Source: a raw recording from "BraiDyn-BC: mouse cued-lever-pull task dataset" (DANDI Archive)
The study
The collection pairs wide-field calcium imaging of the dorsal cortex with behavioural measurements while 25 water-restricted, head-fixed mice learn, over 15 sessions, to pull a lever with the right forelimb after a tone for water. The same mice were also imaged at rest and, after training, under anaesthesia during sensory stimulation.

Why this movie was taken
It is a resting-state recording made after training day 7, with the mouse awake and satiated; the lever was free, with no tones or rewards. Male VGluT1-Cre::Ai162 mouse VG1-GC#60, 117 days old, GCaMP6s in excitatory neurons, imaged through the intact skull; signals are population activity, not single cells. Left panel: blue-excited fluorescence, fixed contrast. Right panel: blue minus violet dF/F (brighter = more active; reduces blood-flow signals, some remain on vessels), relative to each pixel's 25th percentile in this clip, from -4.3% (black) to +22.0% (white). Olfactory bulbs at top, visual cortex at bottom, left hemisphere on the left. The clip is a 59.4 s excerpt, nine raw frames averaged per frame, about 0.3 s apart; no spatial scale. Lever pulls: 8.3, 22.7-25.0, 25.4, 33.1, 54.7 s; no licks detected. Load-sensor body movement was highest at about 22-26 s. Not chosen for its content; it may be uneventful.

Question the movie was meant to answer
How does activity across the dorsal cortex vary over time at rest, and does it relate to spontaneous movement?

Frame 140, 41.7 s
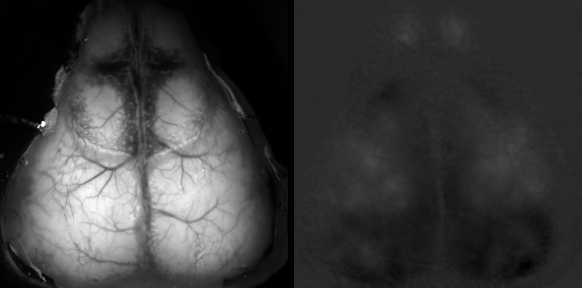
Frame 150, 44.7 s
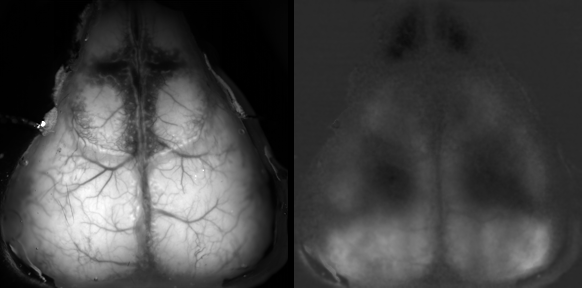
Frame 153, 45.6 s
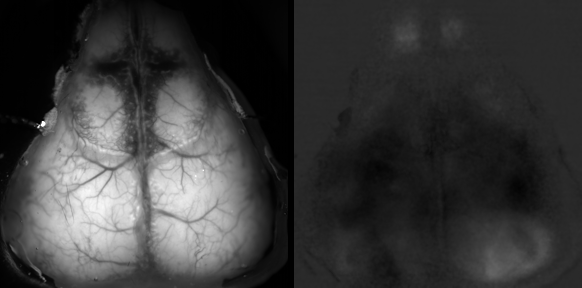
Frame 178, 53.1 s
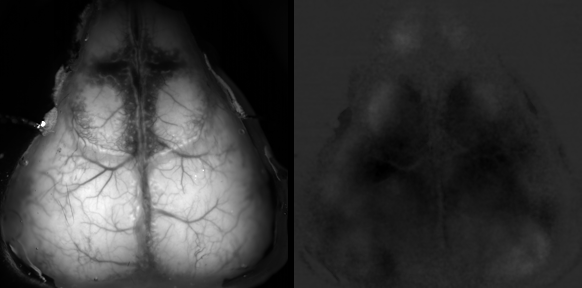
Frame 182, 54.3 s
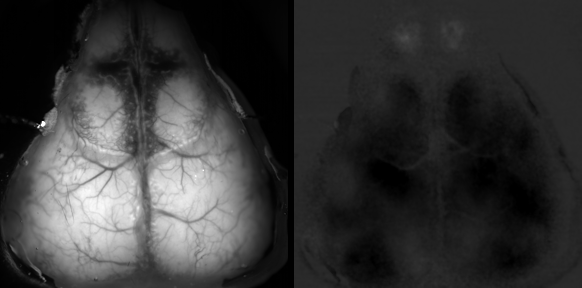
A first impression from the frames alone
Visual events may come in two kinds: paired bursts with the bulbs low, and right-dominant surges with the bulbs high. Seen: during the paired visual bursts near 38.7-39.0, 44.7 and 52.2-52.5 s the bulbs are at or below baseline, and they dim again at 53.4 s. During the right-dominant surges at 35.4 and 49.2 s, and the right-sided remnant at 45.6 s, the bulbs are above baseline. The right-weighted visual response in the large movement (24.6 s) also comes with bright bulbs. At 44.1-45.6 s both change together: bulbs low with a bilateral burst, then bulbs up with a right-sided remnant. The notes treat bulb and visual activity separately. Inference: two brain or respiratory states may exist, one with sniffing or arousal and unequal eye input, the other quiet with shared thalamic drive to both visual cortices. The events are few and the pattern was found after the fact. Left-sided visual activity at 13.5 s with quiet bulbs shows that asymmetry does not require high bulbs.

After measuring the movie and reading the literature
Left-right visual imbalance does not generally track bulbs
In one minute from one resting mouse, right-heavy visual cortex activity came with bright smell centres and more movement, but this did not repeat in five other recordings, so two separate kinds of visual event are not supported.

The claim needed three tests. Respiration, pupil and eye position could not be tested: those traces were not available. Repetition in other movies came out against it, 0 of 5. The asymmetry-size test in this clip also came out against it (14 events, rho 0.07).

Seen: between 35 and 54 s visual bursts at 38.7, 44.7 and 46.8 s rise on both sides with the bulbs low, while right-heavy surges at 35.4 and 49.2 s come with raised bulbs. The reader overstated two points: 52.2 s is left-weighted, and at 53.4 s the bulbs are at baseline. Over the minute, 4 of 7 near-symmetric events have raised bulbs. Yet signed right-weighting does track bulb level here (rho 0.69; raw blue 0.85), more strongly than I expected, and no single event carries it.

It does not generalise: over 90 events in five other movies the correlation is -0.11 (p=0.31), and 7 of 11 right-dominant events come with low bulbs. My explanation is shared movement and arousal, about 65% likely and inferred. The bulbs follow body movement in 5 of 6 clips, and in this clip asymmetry follows movement too (0.79). Removing movement leaves 0.27 in corrected signal. Against me, raw blue leaves 0.67, visual activity follows movement in only 3 of 6 clips and not in this one, and the 35.4 s surge had little movement. A session-specific imbalance between the eyes remains possible.

I had thought duration separated the events. It does so only through movement: the pooled correlation drops from 0.32 to 0.11 (p=0.28), so I withdraw it. A lead remains in one mouse, VG60: 25 of 28 brief bursts fall below the bulb median, and movement does not fully explain it. Three other mice do not show it (14 of 22; p=0.33 after movement).

Could processing produce this? Displacement is at most 0.05 pixel and raw blue shows the same events. Averaging nine frames blurs timing below 0.3 s and hides breathing rhythm and 5-Hz bouts, so burst shape is unsafe. The 25th-percentile baseline sets what counts as below baseline, but ranks do not depend on it. Violet subtraction changes asymmetry values and the partial correlation, so that result is not robust. A one-minute excerpt can produce a chance pairing, which is a serious concern here.

The nearest known result is the source paper, where bulb and visual traces match the pupil in a task session. What is left as new is one unexplained correlation in one clip and one mouse-specific timing lead. Eye input, thalamic drive and sniffing are untested. I score it low.

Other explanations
1. Two states, sniffing with unequal eye input versus quiet shared thalamic drive (about 5%). For: signed AI-bulb 0.69 to 0.85 in this clip, 0.67 after movement in raw blue. Against: 4 of 7 near-symmetric events here have raised bulbs; 0 of 5 movies repeat it. Eye input and thalamic drive are wholly untested.
2. A session-specific right-weighting during arousal, for example unequal light or view for the two eyes (about 20%). For: strong here only; the other two clips of this mouse are mostly left-weighted (14 of 18 and 13 of 17 events). Against: no eye data; one minute.
3. Event duration separates the classes (my own earlier idea, about 5% as an independent effect). Slow events have brighter bulbs (within-movie rho 0.32, 104 events, p<0.002) but this falls to 0.11 (p=0.28) once movement is removed, and 0.17 (p=0.095) in raw blue. Not an independent effect.
4. Saccade or blink responses behind the brief bursts: open, not measured; right-eye video exists in the archive.
5. Known 5-Hz V1-retrosplenial bouts: the 44.7 s map spans both regions, but 0.3 s frames cannot resolve 5 Hz.
6. Blood flow, motion, display or averaging artefact (<5%): raw blue shows the events; see full report.
7. Epileptiform events (<5%): the paper states none were seen (Fig. S2); not tested here.

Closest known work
Nearest: PMC12307678 (opened): bulb and V1 traces both match pupil in a task session. Same: shared arousal signal. Differs: no left-right asymmetry, no resting event classes.
PMC6510533 (opened): ongoing activity is largely bilateral, less so in monocular V1; no bulb.
PMC3610170 (opened): bulb output calcium follows sniff timing even without odour; no cortex.
PMC12894671 (opened): spontaneous 5-Hz bouts in V1 and retrosplenial cortex; voltage imaging, no bulb.
PMC5883328 (opened): arousal depolarises then hyperpolarises V1; no bulb.
PMC5566471 (opened): hippocampal ripples prefer early expiration and need bulb activity; different region.
PMC10506534 (abstract and methods passages): saccade-responsive neurons across mouse visual cortex.
PMC11209646 (abstract only): arousal correlates with global cortical signals.
Left as new: only the unexplained signed bulb-asymmetry correlation in this one clip, and the low-bulb timing of brief bursts in one mouse. Eight searches found neither in print; that is not proof of absence.

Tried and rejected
Asymmetry size as predictor of bulb level: null in main, slightly opposite elsewhere. Signed asymmetry: strong in main, absent in five. Duration as an independent predictor: withdrawn after movement control. My earlier statement that brief bursts are mostly bilateral: withdrawn; only 18 of 50 have |AI|<0.15 in corrected signal, 27 of 48 in raw blue. Single-event dependence of the main correlation: rejected. Lag: broad, peak near 0-0.3 s, no clear lead. Limits: hand-drawn ROIs, post hoc thresholds, six clips of one minute from four mice (three from VG60), three task and three resting clips, movement in 2-s bins.

